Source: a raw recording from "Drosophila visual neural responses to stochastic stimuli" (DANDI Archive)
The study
The authors image neurons of the motion-detection circuit in the optic lobe of living Drosophila by two-photon microscopy while the flies view visual stimuli. They alter ion channel expression in single cell types to ask how the timing of excitatory and inhibitory inputs relates to the speed tuning of motion detection.

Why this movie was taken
It is one of many recordings collected to measure response dynamics of individual cell types in control and manipulated flies. This is a female control fly with no manipulation listed. Mi1 neurons, excitatory medulla inputs to the direction-selective T4 cells, carry GCaMP6f (brighter when calcium rises; 930 nm excitation). One grey fluorescence panel. The clip is an excerpt, raw frames 1897-2676 of 10105, 4 averaged per frame: 195 frames about 0.31 s apart, 0-59.69 s, assuming the stated 13 Hz (the series header says 3 Hz, taken as an error). Clip time 0 is not the recording start. Averaging hides faster changes. Stored frames appear already motion-corrected, which can leave black margins and jumps; 1 px smoothing, fixed contrast, gamma 0.9, enlarged 2x; no bleaching correction. Scale, orientation and the stimulus during the clip are not recorded. Horizontal stripes or uniform flicker are probably stray stimulus light. The clip was not chosen for its content and may be uneventful.

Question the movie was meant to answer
Does Mi1 calcium fluorescence change over time in a control fly during a visual stimulus session, and if so where and with what time course?

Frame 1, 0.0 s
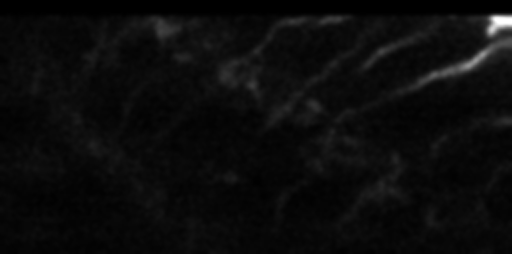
Mi1 neurons here lie mostly at low GCaMP6f fluorescence, with thin neurites running roughly side by side and dim tufts along or near them, as expected for a repeated columnar cell type. From other work, each Mi1 serves about one point in visual space. It receives glutamate from the lamina neuron L1 through inhibitory receptors, so brightening reduces L1's release and relieves Mi1, which depolarises. Calcium then enters, and Mi1 releases acetylcholine onto T4 dendrites in the deepest medulla layer. There T4 combines this excitation with differently timed inputs to detect the direction of bright-edge motion. The recording asks when and where Mi1 calcium rises and falls in an unmanipulated fly, the baseline against which altered ion channels can be judged.

At this moment one neurite outshines its neighbours along much of its visible length, and a compact structure beside it, cut off by the edge of the field, is saturated. The compact structure could be a cell body or a strongly labelled arbor. The bright neurite may hold more calcium, but stronger indicator expression or better alignment with the focal plane would look the same. The tufts are probably layered arbors, though their layers cannot be assigned. A single frame gives no baseline, so activity cannot yet be judged.

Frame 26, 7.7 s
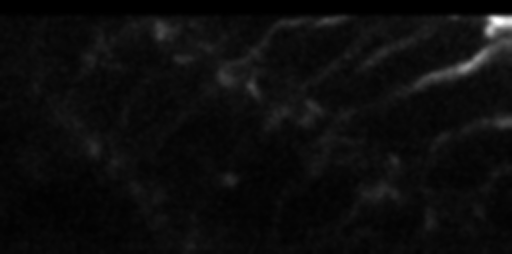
The Mi1 processes divide into sets that brighten and fade at different times, as they could if columns report different points in visual space. The brightest neurite can now be followed into a looped tuft at its far end, probably one of its arbors. That arbor brightens from the start, peaks near 3.1 s and has faded by 5.2 s. The adjacent neurite rises with it at 2.8–3.4 s, whereas a thinner neurite beyond that and its tuft dim around 2.5–3.7 s and recover by 5.5 s. The curved neurite is weak for most of this time and strengthens only after 7 s. Nearly everything shares a brief dip at 6.8 s.

Faint stripes, probably stray stimulus light, appear within the first second and are gone by 5.8 s, so the looped arbor rises inside a striped period and the curved neurite after it. A calcium rise of a few seconds, driven by relief from L1 inhibition, could explain the arbor. However, the bright neurite's far stretch fades with its arbor while its nearer part stays strong, which slight tissue movement through the focal plane would also produce. One such alternation cannot establish a visual response.

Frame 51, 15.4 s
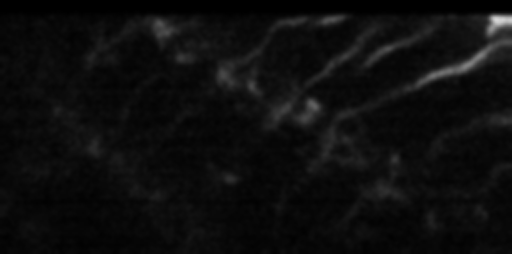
The Mi1 population first changes together, then splits. Neurites, tufts and the compact structure all brighten at 8.0 s and drop by 8.6 s. The main and curved neurites peak again at 9.8 s, and nearly everything is low at 10.5–10.8 s. The columns therefore do not act only on their own.

The faint stripes return at about 10.8 s, and two sets of processes then diverge. The looped arbor and its link to the main neurite brighten from 11.1 s, peak at 12.0–12.6 s with branches clear, hold through 13.8 s and are fading by 15.4 s. A star-shaped tuft in the farthest column and the neurites and tufts of middle columns rise with them at 12.0 s, and one middle column peaks at 15.4 s. The curved neurite and the compact structure fade meanwhile, and the main neurite's nearer part is weak at 12.9 s before recovering by 15.4 s.

The looped arbor has now risen in both striped periods, as it would if a repeating stimulus relieved some Mi1 cells from L1 inhibition. Opposite changes within one cell still point to tissue shifting through the focal plane, which a stimulus could also provoke by making the fly move.

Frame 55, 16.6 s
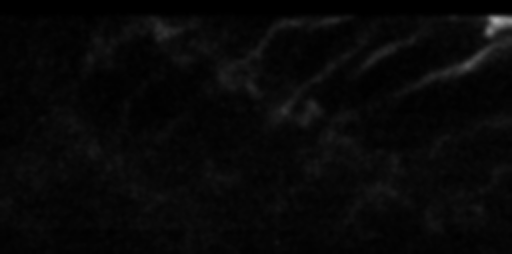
Mi1 fluorescence now changes across many columns together: neurites and tufts dim slightly at 15.7 s, rise at 16.0 s, have partly fallen by 16.3 s and drop sharply by 16.6 s. The rise coincides with the disappearance of the faint stripes between 15.7 and 16.0 s and carries the main neurite well above its 15.4 s level, so a light change acting on many Mi1 cells through L1 is plausible. The fall comes without any return of the stripes. Light falling again could restore L1 inhibition, and GCaMP6f can probably follow much of a drop this quick.

However, the saturated structure and the faint glow between columns dim too at 16.6 s, and while the brightest neurite's near part peaks at 16.0 s, its far stretch and looped arbor are weaker than at 15.4 s. A shared calcium change is therefore not the whole story, and tissue moving through the focal plane is at least as likely. The middle column that peaked at 15.4 s stays visible through 16.3 s but fades with its neighbours, so its brightening was probably not a private, single-column signal.

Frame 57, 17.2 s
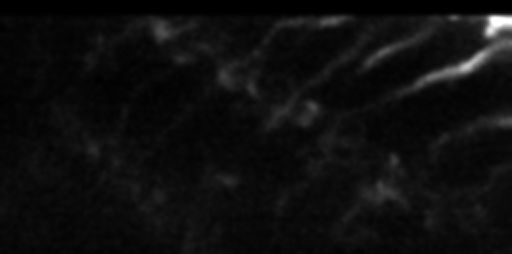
The Mi1 columns regain fluorescence almost as quickly as they lost it, so the fall at 16.6 s was a brief dip rather than the start of a lasting low-calcium state. The brightest neurite, its neighbours and the saturated structure strengthen at 16.9 s and again by 17.2 s, while several tufts become more distinct. A short darkening that let L1 inhibit many Mi1 cells, then lifted, could produce this, with calcium re-entering as the cells depolarise; GCaMP6f can probably follow such a rise.

The recovery is uneven, though. One neurite running to the looped arbor gains little and is weaker near its former tip, where its visible end now reaches farther. A curved neurite and a separate tuft that were barely visible become clear. Different parts of the cells therefore seem to enter the focal plane, which favours a brief tissue movement, perhaps from the fly itself, with any shared calcium change superimposed.

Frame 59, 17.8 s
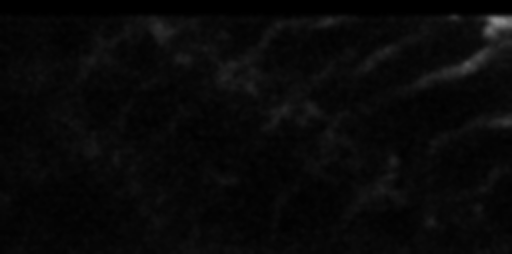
The Mi1 columns lose fluorescence together a second time, about 1.2 s after the dip at 16.6 s, so the population now looks as if it is fluctuating rather than settling. The fall is staged: most tufts have already weakened at 17.5 s while the brightest neurite still holds most of its signal near its bend, and by 17.8 s that neurite, its neighbours and the formerly saturated structure have all dropped steeply. Renewed L1 inhibition could do this, with calcium clearing sooner from thin arbors than from the thicker neurite, and GCaMP6f would follow most of such a fall.

The main neurite, however, looks broader and softer as it dims, and a few faint processes and a small spot near the lower tuft persist or stand out more. That suggests tissue leaving the focal plane again, perhaps through repeated movement of the fly. Two dips are too few to establish a rhythm or tie it to flicker.

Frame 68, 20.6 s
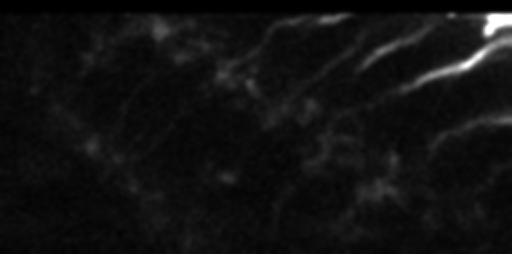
The Mi1 population keeps fluctuating together instead of settling: GCaMP6f fluorescence recovers by 18.5 s, falls at 18.8 s, rebounds at 19.1 s in the neurites and compact structure, falls again at 19.4 s, then climbs slowly and reaches its strongest level of this interval at 20.6 s. With the earlier dips, lows now lie at 16.6, 17.8, 18.8 and 19.4 s, separated by about 1.2, 0.9 and 0.6 s, so they are repeated but not regular. Rapid light changes could impose them by alternately strengthening and lifting L1 inhibition, but so could bouts of body movement. No stripes accompany any of them.

The main neurite stays narrow in the 18.8 s dip, unlike at 17.8 s, which leaves room for shared calcium decline, although a thin process leaving focus can dim without visibly broadening. The 19.1 s rebound is also uneven: the looped arbor and middle columns' tufts stay low while the neurites recover, so the cells do not move as one.

At 20.6 s the tufts form two roughly parallel bands with faint processes between them, fitting Mi1's known layered arbors, although I cannot say which layers these are.

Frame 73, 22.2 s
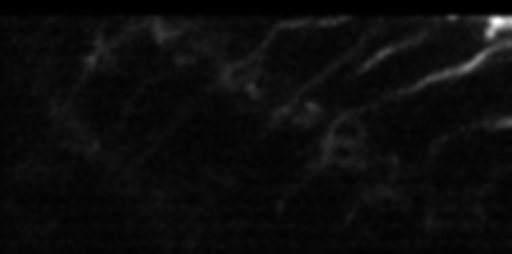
The Mi1 population comes down from its shared high as the faint stripes return at about 21 s, and its processes split again. GCaMP6f fluorescence stays high at 20.9 s and drops by 21.2 s. By 21.8 s the star-shaped tuft in the farthest column, its partner in the other band, several middle-column tufts and the looped arbor exceed their 20.6 s levels, while the main neurite recovers little and the lower tuft and isolated spot stay weak. Most structures then weaken by 22.2 s, the looped arbor and its link less than the lower tuft.

This is the third striped period in which the looped arbor and other arbors gain, so a stimulus-linked response in some Mi1 columns becomes more plausible: light could lift L1 inhibition there and let calcium enter. The main neurite does not follow its own arbor, however, and a focal shift linked to the stimulus would look the same.

The farthest column now shows a thin process joining tufts in both bands, which strengthens the reading of these as layered arbors of single Mi1 cells.

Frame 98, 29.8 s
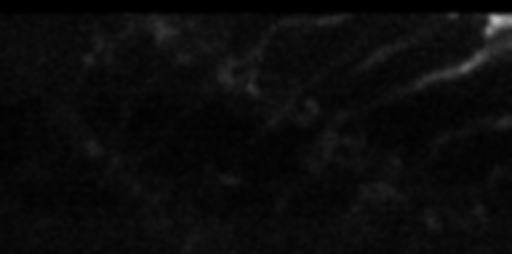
The Mi1 population sinks slowly while the stripes last and recovers abruptly as they vanish. The main neurite halves between 22.2 and 24.9 s and stays low to 25.8 s, with the compact structure and most tufts weak too. By 26.2 s it is about 2.5 times brighter, and the curved neurite, lower tuft and isolated spot also rise. Many Mi1 cells being released from L1 inhibition when the stimulus changes could do this, with calcium re-entering quickly, although a movement triggered by the same change would be equally abrupt.

The recovery is unstable: fluorescence drops at 26.5 and 27.1 s, is broadly high at 27.4–28.0 s, dips at 28.3 s, is high again at 28.9 s and falls by 29.5 s. At 28.6 s several tufts and the isolated spot lag behind the neurites, but the spot and lower tuft are strong again 0.3 s later, so they were not simply clearing calcium sooner for good.

The looped arbor again behaves differently. It is no brighter at 27.4 s than at 23.4 s, although its nearer neurite has doubled, which favours a focal shift or separate signals in the two parts.

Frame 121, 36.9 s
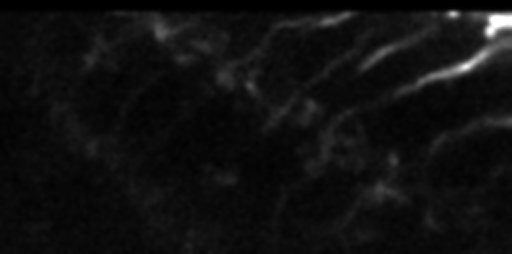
The Mi1 columns pass through another full alternation. The main neurite and compact structure recover at 30.2–30.8 s, then fade as the stripes return at about 31.1 s, and nearly everything is low at 32.0 s. Arbors then brighten in turn within the striped period: a middle column's tufts at 32.3 s, the star-shaped tuft at 32.9 s and the looped arbor at 34.2 s, with a shared dip at 33.5 s. A stimulus crossing visual space could relieve columns from L1 inhibition one after another, but the order does not simply follow neighbouring columns.

Within the main cell, the strongest stretch moves from the bend toward the looped arbor by 34.5 s. Voltage should spread through so small a neuron far faster than this, so an oblique neurite tilting through the focal plane is likelier. The arbor outlasting its neurite also weakens my idea that thin arbors clear calcium sooner.

After a shared low at 36.0 s, the stripes vanish and the main neurite more than doubles within about 0.3 s. By 36.9 s neurites in several columns, the lower tuft and the isolated spot are bright, while the looped arbor only regains its 35.7 s level. This repeats the rise at 26.2 s, so it is probably linked to the stimulus cycle.

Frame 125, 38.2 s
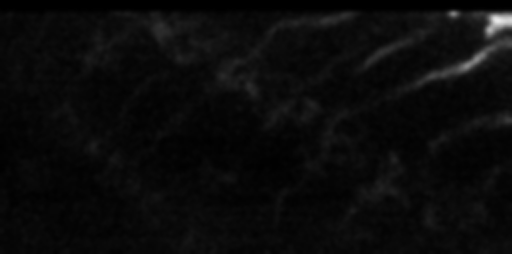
The Mi1 population ends its broad rise with a quick fall. GCaMP6f fluorescence holds or gains slightly through 37.2 s and falls across neurites, tufts and the compact structure by 37.5 s. The main neurite and compact structure are lowest at 37.8 s and regain a little by 38.2 s, whereas the looped arbor, most other tufts and the isolated spot go on falling. The main neurite loses under half its peak, much less than at the 36.0 s low. Stripes stay absent, so this fall does not need a return of that light.

The main and neighbouring neurites dim while keeping their course and width. Calcium clearing from many Mi1 cells as L1 inhibition returns is a reasonable guess, and GCaMP6f can probably follow much of such a fall. Unchanged width is only weak support, because a thin process can leave the focal plane without visibly broadening.

Neurites holding while tufts keep dimming partly revives my idea that thin arbors clear calcium sooner, but the two parts also lie at different places along the cell and a slight tilt of the tissue could separate them.

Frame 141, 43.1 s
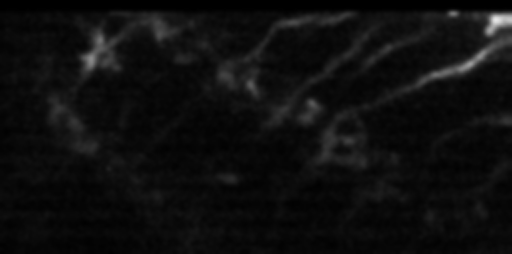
The Mi1 population passes through two rises of different make-up. After a low at 39.1 s, GCaMP6f fluorescence climbs at 40.0–40.6 s in the main and curved neurites, the lower tuft and the compact structure. The stripes return at about 40.9 s, and these structures are low by 41.5–41.8 s. Between 42.2 and 43.1 s the arbors rise instead: the farthest column's star-shaped tuft more than triples and its partner in the other band, the middle column's tufts and the looped arbor follow.

This is the fifth striped period in which the looped arbor gains, so the alternation probably follows the stimulus cycle. The main neurite, its far stretch and the looped arbor are now bright together, which fits calcium entry through a whole Mi1 as L1 inhibition lifts better than the earlier opposite changes do, and weakens focal shift as the only explanation.

Movement may still contribute: a thin neurite in a middle column sharpens, while the curved neurite and lower tuft remain below their 40.0–40.6 s levels. Those two could instead belong to columns seeing a different part of the stimulus.

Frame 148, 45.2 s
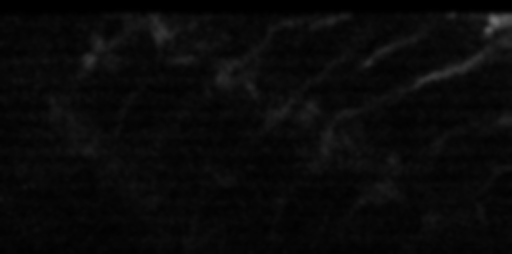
The Mi1 population comes down from its shared high in stages over about 2 s, more slowly than the 0.6 s fall before 37.8 s. GCaMP6f probably clears faster than this, so if calcium is responsible, it is being withdrawn gradually or in steps, perhaps as L1 inhibition returns. The main neurite drops first, by 43.4 s, while its looped arbor holds. Both weaken by 44.6 s, and the neurite rebounds at 44.9 s with a thin neighbour and a tuft near the star-shaped one. By 45.2 s neurites, tufts and the compact structure are all low, and the looped arbor is barely visible.

The stripes continue throughout, so the arbors fade while the probable stimulus period is still under way, as they did in earlier ones. A response that peaks and adapts would look like this. The arbor outlasting its neurite again argues against thin arbors always clearing calcium sooner. Movement still contributes: a faint tuft beyond the looped arbor becomes clearer by 44.3–44.6 s as that arbor fades.

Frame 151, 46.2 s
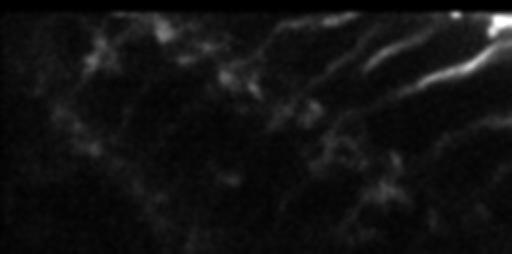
The Mi1 population leaves its low abruptly: GCaMP6f fluorescence stays weak through 45.8 s, edging up only in a few places such as the lower tuft, then jumps by 46.2 s, just as the stripes vanish. The main neurite becomes about 2.5 times brighter within about 0.3 s, and both arbor bands, the neighbouring and curved neurites, the link and looped arbor and the compact structure all take part. Similar jumps came as stripes ended at 16.0, 26.2 and 36.3 s, so the stimulus cycle is probably involved, and the preceding 2 s descent was much slower.

The gaps between columns brighten a little, too little for added stray light to explain the gain. A focal shift would have to favour nearly every structure at once, so calcium entering many Mi1 cells together is the simpler reading, perhaps as a brightening lifts L1 inhibition. GCaMP6f can rise this fast.

Movement has not stopped. The structures shift slightly sideways together, and a thin process between the bands gains little as the rest brightens. A light change could also make the fly move, so the link to the cycle does not by itself prove a calcium response.

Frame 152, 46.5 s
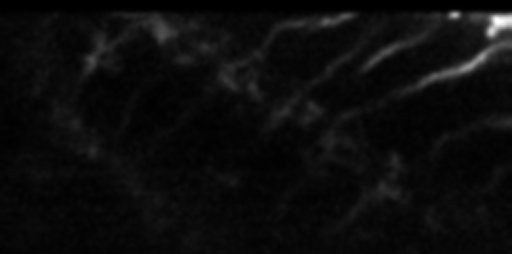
The Mi1 population gives back much of its sudden gain within about 0.3 s. GCaMP6f fluorescence falls in the main and curved neurites, the looped arbor and its link, most tufts of both arbor bands, the lower tuft and the isolated spot, and less in the neighbouring neurite. L1 inhibition returning after a brief brightening could produce such a transient, though this fall is near the fastest GCaMP6f could follow.

Some thin connecting processes escape it. A middle column's neurite and the process joining the farthest column's two tufts keep nearly all their signal, and because the glow between columns drops, they and the thin processes between the bands now stand out clearly. A shared loss of calcium should have reached these too, so the tissue probably also moved to a slightly different depth. Movement may therefore account for part of the jump and its reversal, with shared calcium entry still possible.

The newly continuous neurites strengthen the reading of these tufts as arbors of individual Mi1 cells.

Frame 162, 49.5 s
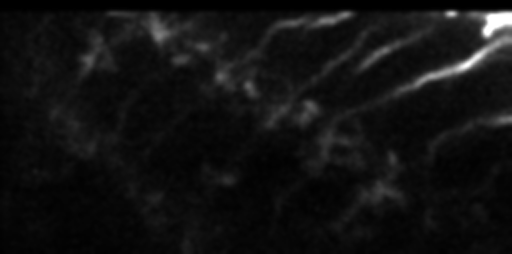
The Mi1 population rebounds, sinks to a low, then climbs past its starting level. Neurites, most tufts and the compact structure brighten again at 47.1 s, but the looped arbor does not. All are dim by 47.7–48.0 s, with the main and curved neurites still narrow and continuous, so shared calcium loss as L1 inhibition returns remains a reasonable guess. Movement also acts: at the low, a thin process in the farthest column stays visible as nearly everything else fades.

The recovery comes in two steps. The main and curved neurites, the compact structure and part of the lower tuft strengthen by 48.6 s, whereas most tufts in the two bands, including the star-shaped one, regain their signal only by 49.5 s. Voltage spread within a small Mi1 could not explain such a lag; slower calcium build-up in the arbors or a focal shift could.

At 49.5 s the main neurite, its link and the looped arbor are bright together, the link more so than at 46.2 s, which fits calcium entry throughout one Mi1. No stripes are present, so bright arbors are not confined to striped periods. The neighbouring neurite rises only slightly above its 46.5 s level, so the columns do not gain equally.

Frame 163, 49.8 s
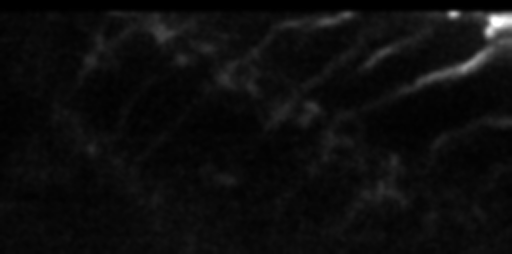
The Mi1 population loses its new high within about 0.3 s, so that peak was brief. GCaMP6f fluorescence falls steeply along the main neurite, the near part of the curved neurite, the star-shaped tuft, the looped arbor, the middle columns' tufts and the lower tuft. L1 inhibition returning to many columns could cut calcium entry this way, but a drop this large is near the fastest GCaMP6f could follow.

The loss is also uneven in ways that suggest movement. The curved neurite dims far more near the field edge than at its distal bend, the main neurite looks broader and slightly doubled, and several structures shift a little together. Thin processes between the bands persist, and a small spot near the compact structure keeps nearly all its signal. Tissue probably moved during the averaged frames, so the whole-cell calcium rise I favoured at 49.5 s is less secure, although shared calcium loss may contribute.

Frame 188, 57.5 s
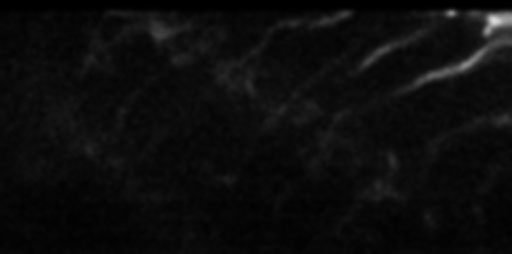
The Mi1 population divides once more into two sets of processes that alternate with the stripes. The main neurite, compact structure and lower tuft rebound at 50.2 and 50.8 s and are still fairly bright when stripes return at about 51.1 s. By 52.3–53.5 s the lower tuft, neighbouring neurite and distal curved neurite have faded, while the looped arbor, its link and a thin middle-column neurite become clearer. The main neurite holds to about 53.2 s. Nearly everything is low at 55.1 s, though the farthest column's tufts brighten at 55.4–55.7 s. The stripes vanish at about 56 s and the first set returns by 56.9 s. At 57.5 s it is dimming slightly, with the neighbouring neurite near its 49.8 s level and the looped arbor faint.

This is the sixth such exchange, so it probably follows the stimulus cycle. Mi1 cells seeing different parts of the stimulus could gain and lose calcium in opposition, but the main neurite and its own arbor fall in different sets, which argues that movement carries parts of the tissue through focus in step with the cycle. The shared low at 55.1 s is harder to explain that way, so calcium loss from many Mi1 cells under renewed L1 inhibition may add to it.

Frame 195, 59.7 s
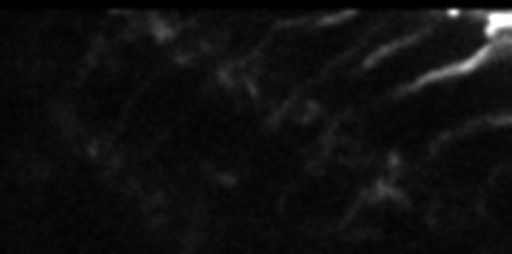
Some Mi1 arbors now join the neurites in a higher-fluorescence state, so the recovery that looked mainly neuritic at 57.5 s was incomplete. The lower tuft brightens strongly by 57.8 s and stays bright. One middle column's tufts are clearest at 58.2–58.5 s, when the isolated spot is also gaining, then fade by 59.4 s and partly return. The star-shaped tuft, the other middle column's tufts and the looped arbor stay weak. Calcium entering several columns as L1 inhibition lifts could explain the rise, but the same set of structures has been favoured in every stripe-free period.

The cells do not stay fully in step: the main neurite and compact structure remain strong or gain, while the neighbouring neurite dips at 59.1 s and recovers by 59.7 s. The main neurite also broadens at 59.7 s, so movement probably still contributes.

Over the clip, Mi1 fluorescence changes on two time scales: fast shared fluctuations within 0.3 s to about 1 s, and a slow exchange between two sets of processes about every 10 s, in step with stray stimulus light. The slow change is probably stimulus-linked, but without a movement control I cannot say how much of it is calcium.

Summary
Each Mi1 neuron serves about one point in visual space. From other work, L1 inhibits it with glutamate, and GABA also shapes its responses [PMC6845231]. Brightening reduces L1's release, so Mi1 depolarises, calcium enters, and it releases acetylcholine onto T4 dendrites, supplying excitation for motion detection.

Here, Mi1 neurites and tufted arbors, arranged in two rough bands, fluctuated throughout without a lasting change of state. Fast changes were shared by nearly all structures: highs at 8.0, 20.6, 27.4, 36.9, 46.2 and 49.5 s, and lows at 6.8, 10.8, 16.6, 17.8, 25.8, 36.0, 45.2, 48.0 and 55.1 s, some only 0.3 s from a high. A slower exchange ran beneath them. Faint stripes, probably stray stimulus light, came and went about every 10 s, present for roughly 5 s. While they were present, the looped arbor and the farthest column's star-shaped tuft were about a third brighter; while absent, the curved neurite and lower tuft were brighter, as were the main neurite's near part and compact structure in all but the first cycle. The main neurite often jumped as stripes ended, about 2.5-fold at 26.2, 36.3 and 46.2 s.

This timing makes a visual response plausible. Parts of one cell nevertheless changed in opposite directions, so tissue movement through focus probably contributes, perhaps provoked by the stimulus itself.

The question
Yes for fluorescence, only partly for calcium. Mi1 GCaMP6f fluorescence changes in this control fly, in neurites, arbors of both bands and the compact structure. The looped arbor and star-shaped tuft rise over the first 2–3 s of a striped period and usually fade before it ends; the main neurite sinks over several seconds of stripes and recovers within about 0.3 s of their end. The stripes thus supply a rough stimulus clock, though not what was shown. In another control fly of this dataset, fluorescence over most of the tissue also fell while stripes were present and rose in their absence; in a second recording of this fly it did not follow the cycle. Unchanged neurite width does not prove a calcium change, because width was unrelated to brightness here. Without a movement control, the movie cannot separate calcium from focus or give the true time course.

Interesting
1. Two sets of processes alternated with the stray light in all six cycles: the looped arbor and star-shaped tuft against the curved neurite and lower tuft. I am fairly confident of the link to the cycle, but unsure whether the cause is opposite calcium signals in different columns or stimulus-evoked movement between depths. Repeat with a calcium-insensitive red marker and fast volumetric imaging, aligned to the stimulus record.

2. The main neurite brightened abruptly as stripes ended, strongly at 16.0, 26.2, 36.3 and 46.2 s, after slow declines in the striped periods. Many Mi1 cells being released from L1 inhibition at once could do this, and so could a startled fly. I am confident of the timing and moderately unsure of the cause. Test the same light step in flies with movement tracked, and in flies expressing a calcium-insensitive marker.

3. Fast dips shared by most structures, as at 16.6, 17.8, 18.8 and 19.4 s, were irregular rather than rhythmic and larger on average in stripe-free periods. The glow between columns often dimmed with them. Movement or shared light changes could cause them, and my confidence in a calcium origin is low. Unaveraged frames aligned to the stimulus, with the red marker, would decide.

